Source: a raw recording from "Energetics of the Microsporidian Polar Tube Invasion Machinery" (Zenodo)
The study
The authors study the energetics of the polar tube, the invasion apparatus of microsporidia. In this experiment, live Anncaliia algerae spores are filmed in a polar tube firing (germination) assay in medium thickened with 0, 0.5, 1, 2, 3 or 4% methylcellulose, which raises viscosity; 0% is the control.

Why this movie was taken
It is one recording of many, spore 8 of the 1% condition; the collection was made to record firing across the methylcellulose conditions. There is a single greyscale panel of high-speed transmitted light (exact contrast method uncertain) and no fluorescent marker: brightness reflects refraction and focus. Scale 0.1524 µm per pixel; field 97.3 by 25.8 µm. 206 frames, 7.59 ms apart (about 132 per second), 0 to 1.56 s. Time 0 is only the clip start; the germination trigger, its timing and the temperature are unknown. The authors cropped the clip in space and time around one spore, not marked here, and other spores and tubes may be in view. All frames are kept, with light smoothing and a contrast curve that boosts faint detail. The clip was not chosen for its content and may be uneventful.

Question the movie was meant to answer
In 1% methylcellulose, does a spore fire its polar tube during the clip and, if so, when, how far and how fast does the tube extend?

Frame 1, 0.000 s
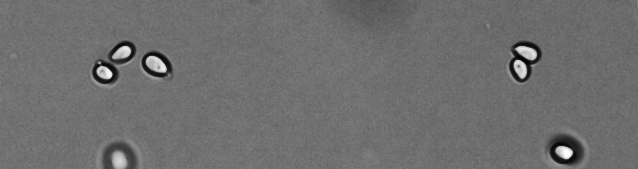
These are dormant spores of Anncaliia algerae, a microsporidian parasite, each apparently still holding its infection apparatus inside. From other work, a thick chitin and protein wall encloses the sporoplasm (the infectious cell), a posterior vacuole, and a long polar tube coiled within the spore and anchored at the apical end beneath a thinner patch of wall. On germination, internal pressure is thought to rise, probably with water entry and vacuole swelling. The tube then bursts through the apex and is thought to turn inside out as it lengthens, typically reaching tens of micrometres within about a second before carrying the sporoplasm through. Methylcellulose thickens the surroundings, so the experiment asks how extra drag affects a tube driven by a limited energy store.

Five ovoid spores, roughly 4 µm long, lie in focus in two clusters, with two others at different depths. Their bright, strongly refracting interiors suggest dense, unemptied contents, and no extended tube is visible. Small specks touch the ends of two spores in the left-hand group; they could be early apical protrusions or merely adhering debris. So the spores look unfired, though internal priming would be invisible here, and nothing yet shows which one, if any, will germinate.

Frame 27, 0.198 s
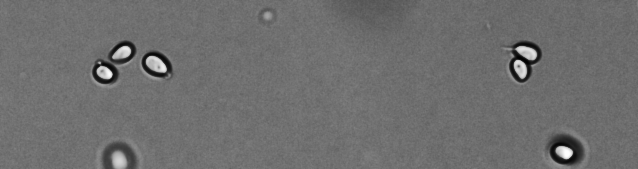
The upper spore of the right-hand pair has begun to fire. Its pointed end, facing the other group, shows no tube through about 0.13 s, bears a short bright stub by 0.167 s, and by 0.198 s extends a thin, straight filament roughly 2 µm long. The apical wall has therefore probably been breached between 0.13 and 0.17 s, and the polar tube is emerging along the spore's long axis. The visible tip gains very roughly 1 µm in 30 ms, or tens of µm/s, though so short a length makes this uncertain.

The spore body remains bright and similar in shape, so it shows no sign of having emptied; probably only a small part of the coiled tube has everted, pushed by internal pressure. The spore touching it shows no tube, so contact has not visibly triggered it. The specks on the left-hand spores have not lengthened, which favours adhering material over early protrusions.

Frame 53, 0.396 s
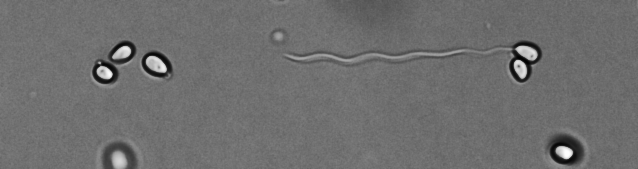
The spore is now firing its polar tube at full power. The tube has gone from about 2 to 35 µm, roughly eight spore lengths, in 0.2 s. Its tip covered only about 1 µm in the first 30 ms, then sped up from about 130 to roughly 240 µm/s, with no slowing yet.

The tube is laid down in shallow waves, and each bend, once formed, keeps its distance from the spore to within about 1 µm while new length appears beyond it. This favours eversion, with tube material carried through the lumen and turned out at the tip, over a preformed rod sliding out through the medium. Eversion would largely confine outside drag to the advancing tip, which may help explain acceleration in methylcellulose, though friction inside the tube should still grow with length.

The slow start probably reflects pressure building or the apical opening clearing. From about 0.35 s, with some 20 µm of tube out, a small dark spot appears inside the spore at the end away from the tube, where it had been uniformly bright. It is probably the posterior vacuole swelling, or space left by the departing coil. The spore keeps its outline, no cargo is visible in the tube, and the touching neighbour, whose own small dark mark has been there from the start, has not fired.

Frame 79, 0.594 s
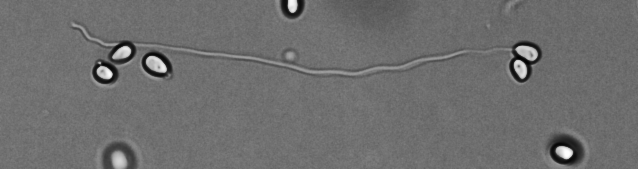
The polar tube is still extending, but it has passed its fastest phase. It peaks at roughly 250 to 300 µm/s until about 0.46 s, then slows to around 100 µm/s, reaching about 70 µm, twice its length at 0.396 s. Slowing begins as the tip reaches the upper left-hand spore, and the length added beyond it is kinked and angled away. Contact may be deflecting and braking the tip, but falling spore pressure, dwindling coiled tube or growing internal friction could contribute. The touched spore stays put, so the tube probably skims past rather than piercing it.

The whole middle of the tube sways about 2 µm sideways, partly in the same direction as drifting particles, so the tube is flexible and moves with the medium. Yet its bends keep their distance from the spore to within about 1.5 µm while roughly 35 µm is added at the far end. A rod sliding out would carry its bends along with the tip, so this supports eversion.

The dark spot at the rear of the firing spore enlarges steadily, while its neighbour's interior stays the same. The spore is therefore changing inside as the tube leaves it, probably by vacuole swelling or loss of contents, although no sporoplasm has emerged.

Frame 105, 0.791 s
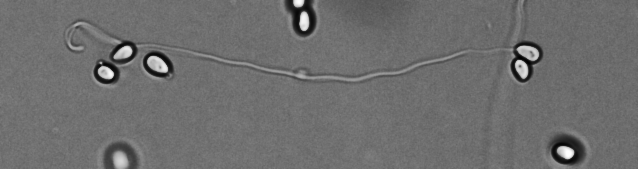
The first spore's tube has almost finished extending. It adds about 5 µm by 0.662 s, at roughly 70 µm/s, to reach about 75 µm, then gains little or no measurable length. From about 0.7 s its free end beyond the touched spore stops advancing, swings through depth and turns from a zigzag into a smooth hook. Probably the everting tube is nearing full length or the driving pressure is fading. The hook could come from residual push, relaxation of a flexible tube or fluid drag; a J-shaped hook is also described at the tip of extruded *A. algerae* tubes (PMC10468886).

A second polar tube, from a spore outside the view, crosses beside the right-hand pair, spanning most of the field's height within about 70 ms, so at roughly 300 µm/s. The pair's unfired spore is not its source.

A third spore begins to fire. From about 0.73 s the lower spore of the left-hand group puts out a faint, defocused stub from the end facing the middle of the field, which reaches roughly 2 µm by 0.791 s. That is tens of µm/s, as slow a start as the first spore's.

The new bump on the first tube is not cargo: a free particle drifted onto it from outside. The dark region in its spore spreads into a curved band, so the spore is still changing inside after the tube has stopped. Cargo may be on its way, but none has emerged.

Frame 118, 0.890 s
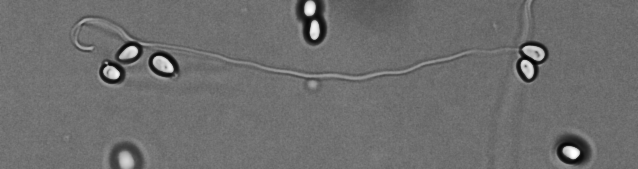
The third spore's polar tube now accelerates. It runs from the lower left-hand spore as a wide, defocused pair of edges, passing below its neighbours toward the middle of the field. It grows from about 2 µm at 0.79 s to roughly 18 µm, speeding up from tens to nearly 300 µm/s. From about 0.86 s a dark patch opens inside that spore at the end away from the tube, as it did in the first spore while that one fired. The patch and the root of the tube together make this spore the source.

The first spore's polar tube has stopped lengthening and is carried with the medium. The fired and touched spores drift about 1 µm together with their spacing unchanged. The hook keeps its form, although its root bows outward, probably a flexible tube relaxing or yielding to flow. Eversion looks finished, but the dark band in the fired spore still grows, so contents may still be moving. In another microsporidian, *Vairimorpha necatrix*, tubes also pause at full length while sporoplasm passes through (PMC10931468).

The bump leaves the tube by about 0.87 s as a round particle on its other side, without tugging it. This supports a free particle passing at another depth. No sporoplasm is visible outside either spore.

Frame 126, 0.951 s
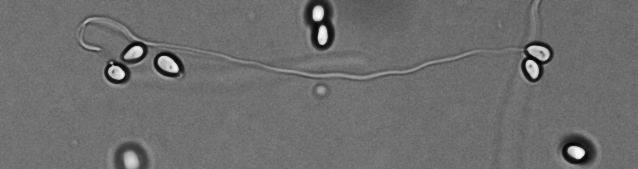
The third polar tube is now being driven out at full speed. Its out-of-focus pair of parallel edges lengthens away from the lower left-hand spore, crosses the first tube and passes below the upper-middle spores. Its front gains roughly 17 to 20 µm from 0.898 to 0.951 s, or about 300 to 400 µm/s, with no clear slowing. That directed advance far outpaces the roughly 1 µm drift of spores and particles, and brings the tube to nearly 40 µm. The source spore's dark internal patch is enlarging as the tube leaves it.

The first tube does not bend where the two cross, so they probably lie at different depths.

The first tube gains no length and its hook simply drifts along, supporting the view that extension has ended. The dark band in its spore is still growing slightly, and no sporoplasm is visible.

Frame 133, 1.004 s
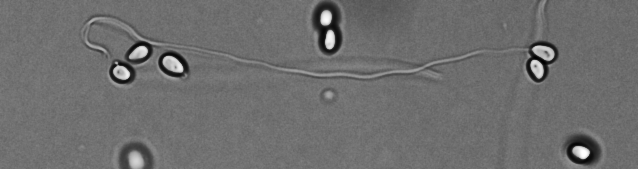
The third spore's polar tube is still extending, but more slowly. Its front advances about 12 µm, roughly 1 µm of which is shared drift. It moves at about 250 to 300 µm/s until 0.974 s, then nearer 180 µm/s, and the tube is now close to 50 µm long. This slowdown probably reflects falling spore pressure, less remaining coil or more internal friction, although growth through depth distorts apparent speed.

The tip sharpens as it crosses the first tube by 0.997 s, so the third tube is angling toward that focal plane. The paired edges at its end are most likely one defocused tube's optical outline, not a branch. The first tube is not visibly deflected, giving no evidence of contact.

The first tube's free end bends toward the lower left-hand spore and appears 1 to 1.5 µm longer. Flexible relaxation or a segment entering focus is likely, but slight residual eversion remains possible. The dark interior of the third spore enlarges quickly, and that of the first a little more, while their unfired neighbours do not change. No sporoplasm is visible.

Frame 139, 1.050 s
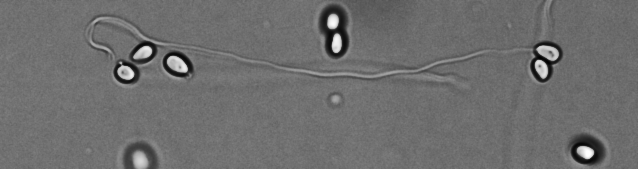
The third spore's polar tube is still everting, but it has clearly entered its slow phase. Its tip advances about 4.5 µm in 46 ms, of which up to about 1 µm is drift, leaving roughly 80 µm/s against about 180 µm/s before. The tube is now a little over 50 µm long. Fading pressure, a shrinking coil or rising internal friction could each explain this.

From about 1.035 s the newest segment bends away from the tube's axis, with no spore or particle visibly in its path. The first tube's end also kinked as it slowed, so a weakly driven, flexible tip may buckle or wander without hitting anything. That weakens my earlier idea that contact braked the first tube, though obstacles or curvature at another depth could be missed.

The first tube's tip creeps up to about 1 µm further toward the lower left-hand spore, blurring as it goes. A segment tilting through focus is likelier than renewed eversion, since the rest of the hook does not move. The third spore's interior keeps darkening as it discharges; the first spore's has nearly levelled off. No sporoplasm is visible.

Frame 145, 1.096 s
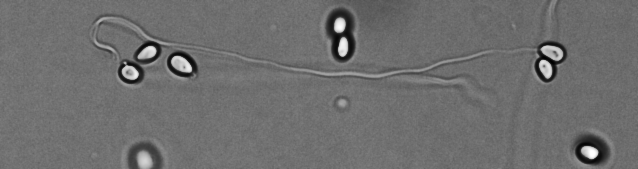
The third polar tube keeps everting, but at a low, steady rate instead of fading further. Its tip gains about 5 µm in 46 ms, of which roughly 1 µm is shared drift, leaving about 90 µm/s, close to the 80 µm/s of the last interval within error. The tube is now about 55 µm long. Some driving pressure and unspent coil therefore probably remain.

The bend seen last time moves little beyond the drift, while new length appears past it as a second, shallower zigzag angled away from the axis. This fits material being added at the tip, and a weakly driven end that buckles or wanders, although the blurred end is leaving the focal plane and a turn in depth could hide true length.

The first tube and its hook mainly drift with their spores, so its extension looks finished. Inside the third spore the dark region continues to grow, in step with its discharge, and no sporoplasm is visible outside.

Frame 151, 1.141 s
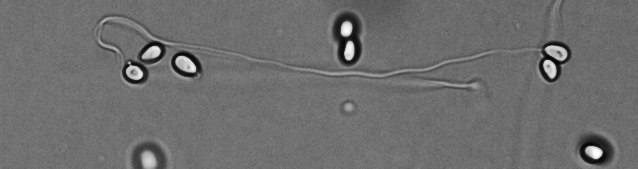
The third polar tube makes no visible headway, and its free end reorganises. Since 1.096 s the shallow zigzag past the bend has faded and shortened in view, while the shaft behind it straightens and from about 1.126 s ends in a compact bright spot. That spot moves only about 1 µm more than the roughly 0.8 µm drift of the spores, with a faint remnant still beyond it. The likeliest reading is that the flexible end is swinging into depth, so the spot is a turn seen nearly end-on. Eversion could therefore continue unseen, and I cannot give a true speed. Relaxation or slight recoil as driving pressure fades would also fit.

The spot could instead be the first sporoplasm material at the tip, but it is small, and the remnant beyond it argues against this being the true end. The source spore goes on darkening inside, so it is still swelling its vacuole or losing contents, while the first tube only drifts. Delivery remains unproven.

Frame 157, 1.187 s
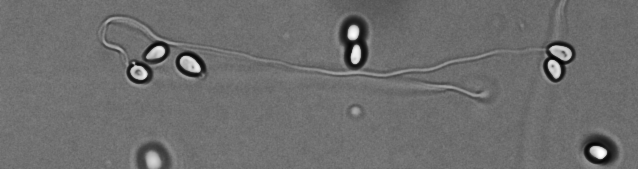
The third polar tube gains almost no length in the focal plane, where its outer end is bending rather than advancing. Its visible tip shifts about 2 µm in 46 ms, but nearby spores drift 0.6 to 1.2 µm in the same time. Most of what remains is sideways, and the in-focus path gains less than about 1 µm, close to measurement error. From about 1.164 s the straight end section bows into a shallow S behind the tip. A weak residual push could be buckling the flexible tube against viscous drag, or the tube may simply be relaxing or tilting.

The bright spot stays at the visible tip without growing or detaching, and a faint, wide halo surrounds it. This favours a turn in depth over emerging sporoplasm, with the rest of the tube out of focus, so it may still be lengthening unseen.

The middle spores drift almost twice as far as the left-hand group and close on the first tube without bending it, probably because they lie at another depth. The third spore's interior is still darkening, and delivery is still unseen.

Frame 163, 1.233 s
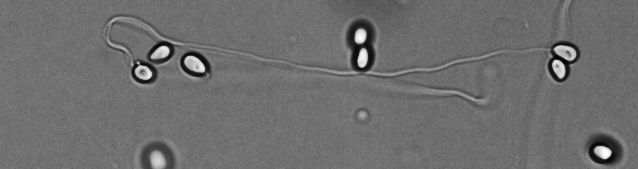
The third polar tube adds no length in focus over this interval. Its visible tip shifts about 1 µm, almost entirely sideways, while nearby spores drift 0.6 to 0.8 µm along the axis, so the section past the bend looks slightly shorter. The tiny hook opens and its bright spot weakens. That supports a turn in depth over sporoplasm held at the tip, and suggests a flexible tube relaxing or tilting.

However, the faint, out-of-focus ring that surrounded the tip at 1.187 s now lies a few micrometres away, having moved against the drift. It could be the tube's true end still everting at another depth, discharged material or a passing particle, and it is too faint to decide. The third spore's interior continues to darken, which leaves room for an unfinished discharge.

The middle pair drifts until the lower spore's outline meets the first tube, which still does not bend, again favouring different depths. No sporoplasm is visible outside the spores, and delivery remains unproven.

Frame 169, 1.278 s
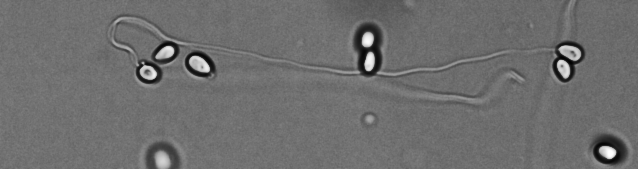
The third polar tube is still everting: the faint ring from my last note now resolves into the tube's continuation. Between 1.240 and 1.263 s a curved segment sharpens beyond the old bend, joined to it, and ends in a small hook. The bright spot was therefore probably a turn in depth, and the tube went on growing out of focus.

From ring to hook, the leading end moves about 5 µm in 46 ms. Roughly 1 µm is drift, leaving about 90 µm/s, close to the slow phase before it left focus. A flexible end tilting back into view could explain some of this. The projected length from its spore is about 60 µm, and the true length is greater.

The new end turns sharply after about 1.256 s with no visible obstacle, again suggesting a weakly driven tip that buckles or wanders. The middle spore now overlaps the undeflected first tube, strongly favouring different depths. No sporoplasm is visible.

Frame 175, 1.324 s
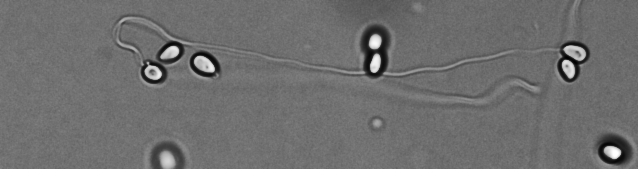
The third polar tube is probably still everting, but more weakly. Its tip moves about 2.8 µm in 46 ms, of which 0.8 to 1 µm is drift shared with the spores, leaving roughly 40 µm/s against my earlier 90. Most of this comes before about 1.301 s, and the last frames add little beyond drift. Fading pressure or an almost spent coil would fit, though a turn in depth could again hide length.

The sharp terminal hook opens into a smooth, shallow wave as its crest sinks about 1 µm, so some of the tip's advance is unbending. The segment past the old bend still seems 1 to 2 µm longer, close to measurement error. A flexible tube that buckles and then relaxes explains this better than a fixed kink.

The first tube only drifts with its spores. The dark band inside its spore has scarcely changed since about 1.0 s, so that spore has reached a plateau, whereas the third spore's is still growing. No sporoplasm is visible at either tip.

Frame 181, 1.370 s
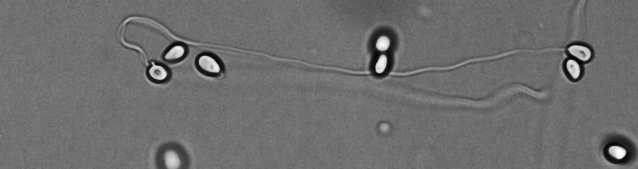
The third polar tube has probably stopped everting, or nearly so. Its tip moves only about 1.4 µm in 46 ms, while nearby spores drift 0.9 to 1.2 µm in the same direction. What remains is mostly sideways, within error of no growth, and there is no burst of advance like that before 1.301 s. Driving pressure or stored coil is therefore probably spent, although unseen growth in depth cannot be excluded because this tube has left focus before.

The last wave sinks and flattens a little more while its tip gains nothing. That suggests a flexible tube relaxing once internal push fades, though slow rotation in the medium would look similar.

The first tube's hook drifts along with the lower left-hand spore its end lies against, so the two may touch, but nothing shows piercing. The dark band in its fired spore grew as the tube extended, whereas the small mark in the unfired neighbour has been there unchanged from the start, so the band does reflect firing. It cannot say how much content has left. No sporoplasm appears at either tip.

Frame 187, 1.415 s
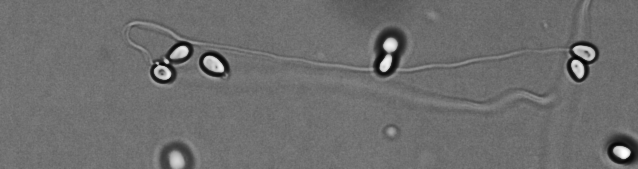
The first spore's polar tube shows its first change in contents since it stopped growing, perhaps the start of delivery. At about 1.40 s a small bright spot appears between the two left-hand spores, a few micrometres from where the tube's end meets the lower one. In the same frame the last limb of the hook begins to dim, losing about half its contrast by 1.415 s, and the stretch next to the fired spore dims by about a third. The hook also flattens by about 1 µm relative to the spores beside it. A tube narrowing as its cargo leaves would do all this; in *Vairimorpha necatrix*, empty tubes are narrower than cargo-filled ones (PMC10931468). Tilting could dim and flatten the hook, but would not make a spot.

The spot is less than 1 µm across and its join to the tube is hidden. It could still be an early stub of another tube, which should lengthen, or an adhering speck turning into view.

The third polar tube has probably finished everting. Its tip drifts about 1.2 µm along the axis in 46 ms while nearby spores drift 0.9 to 1.1 µm, and its last wave shifts sideways with it without changing form. Growth in depth is still possible.

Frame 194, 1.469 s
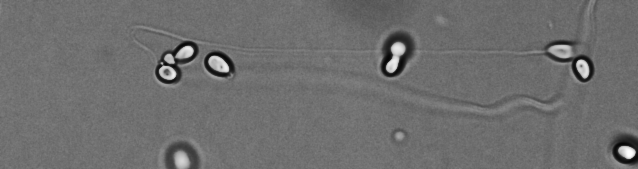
The first spore's polar tube is shortening, probably while its sporoplasm emerges at the far end. The spot between the two left-hand spores, beside the tube's end, swells fastest after about 1.44 s and by 1.469 s is a bright drop about 1.5 µm across. A tube stub would have lengthened into a filament, so this is probably the sporoplasm, although its join to the tube is not resolved.

Meanwhile the tube loses its waves by about 1.453 s and becomes thin and faint, first near its end, then along its whole length, as if taut and losing contents, though defocus also dims it. Its two ends stay about 59 µm apart in a straight line until 1.46 s, because the fired spore still clings to its neighbour. Tension must therefore have built up. Then, in the last 8 ms, the spore jumps about 4 µm toward the tube, against the drift, at over 500 µm/s, faster than the tube itself was fired.

Slack removal and the jump together imply about 5 µm of shortening, more if the flattening hook is counted. *A. algerae* tubes are known to shorten rapidly once the sporoplasm is released (PMC10468886), probably by elastic recoil. The third tube only drifts.

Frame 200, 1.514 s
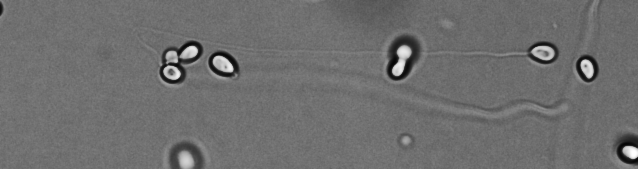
The first spore is probably delivering its sporoplasm, and its tube keeps recoiling. The drop at the tube's far end swells to about 2.5 µm including its dark rim and fills the gap between the left-hand spores. Meanwhile the fired spore comes about 3.5 µm closer to the touched spore, over half of that in the first 15 ms. The hook's turn only drifts with its neighbours, so it is the spore end that is drawn in, which brings total shortening to near 10 µm, or 13%.

From about 1.476 s the stretch near the spore becomes wavy again and regains contrast, so some of this shortening is slack. Once the spore broke free, the tension there was evidently released; uneven elastic recoil or buckling fits better than a uniformly taut tube.

The hook fades strongly, consistent with contents having passed through, though defocus contributes. The fired spore's dark internal region also enlarges after its long plateau, suggesting a last loss of contents, although the spore turned as it jumped. Membrane identity and entry into a neighbour remain unproven.

The third tube mainly drifts; its tip now looks rounder, perhaps early emergence or just refocusing.

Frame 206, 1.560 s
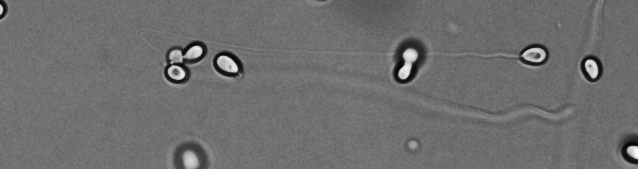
The first spore's tube is still recoiling, but more slowly, and its probable sporoplasm has stopped visibly growing. The fired spore moves about 1.2 µm toward the tube while its neighbours drift about 0.7 µm the other way. The far hook only drifts, so the ends approach by nearly 2 µm, at about 40 µm/s against an average near 80 before, bringing total shortening to around 12 µm. After the sudden release, this gentle pull fits an elastic tube relaxing against viscous drag.

The drop stays about 2.5 µm across with its rim beside the tube's end, rounded and almost as bright as before, as expected of a sporoplasm that has rounded up outside. The fired spore's dark internal region grows clearer, supporting emptying. The third tube gains no length and its tip looks narrower again, so the earlier rounding was probably refocusing.

The clip thus shows firing from about 0.15 s to 75 µm, peaking near 250 to 300 µm/s, with probable delivery from about 1.4 s; host entry is not shown.

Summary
*Anncaliia algerae* spores store a coiled polar tube that, from other work, is driven out by internal pressure, turns inside out as it grows, and carries the sporoplasm through. At 0 s the spores in focus look unfired. The upper spore of the right-hand pair breaches its apex at 0.13-0.17 s. Its tube reaches 35 µm by 0.396 s, slows from about 0.46 s, and ends near 75 µm around 0.66 s. From about 0.35 s a dark region opens at the rear of that spore, grows until about 1.0 s and then levels off; unfired neighbours do not change. A tube from outside the view crosses at about 0.6-0.67 s. A third leaves the lower left-hand spore from about 0.73 s, with the same internal darkening, and is at least 60 µm long when it stalls by about 1.37 s. The first tube stays at full length until about 1.40 s, when a drop appears beside its far end, probably sporoplasm, and swells to about 2.5 µm with its rim. As it grows, the tube thins, its waves straighten, the spore is snatched off its neighbour at about 1.46 s, and the tube recoils by roughly 12 µm. Host entry is not seen.

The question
Yes, a spore fires in 1% methylcellulose. If the right-hand spore is the intended one, the movie answers this clearly for onset (0.13-0.17 s), length (about 75 µm) and speed: a slow start, a peak of 250-300 µm/s until about 0.46 s, then about 100 and 70 µm/s. The 0.000 s frame shows it unfired, 0.167-0.662 s show extension, and 0.890 s shows the full tube. Lengths are projected and could miss depth. The third tube, from the lower left-hand spore, supports a similar course: a slow start, about 300 µm/s or a little more, then 80-90 µm/s; only its true length is uncertain. The peak is close to the 300 µm/s reported for this species (PMC10468886). The movie cannot show what viscosity does without the other conditions, nor the delay from trigger to firing.

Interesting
1. Recoil at probable delivery. The tube shortens by about 12 µm as the drop grows, and its tension is strong enough to tear the spore off its neighbour at over 500 µm/s. The wall was probably held stretched by pressure or cargo. I am confident of the shortening, less so of its cause. A 0% recording of the same dataset shows the same order of drop, thinning and recoil, so thickened medium is not required. Test: label tube protein and sporoplasm membrane, and track length and diameter across viscosities.

2. Pause before cargo. About 0.7 s separates the end of extension from the drop, matching the pause during sporoplasm passage described in *Vairimorpha necatrix* (PMC10931468). In one 0% recording the pause is nearer 0.4 s, and the drop plainly forms at the tube's end. Passage may be a slower step that viscosity lengthens, but two spores cannot show it, and here the drop's join is unresolved. Test: label nuclei or sporoplasm membrane and time their passage in many spores per viscosity.

3. Darkening of firing spores. Both fired spores in focus darken from the rear, starting while the tube is still extending. This could be the posterior vacuole swelling or space left by the coil and cargo. I am confident of the change, unsure of its cause. Test: label the vacuole membrane and sporoplasm and follow both volumes during firing.

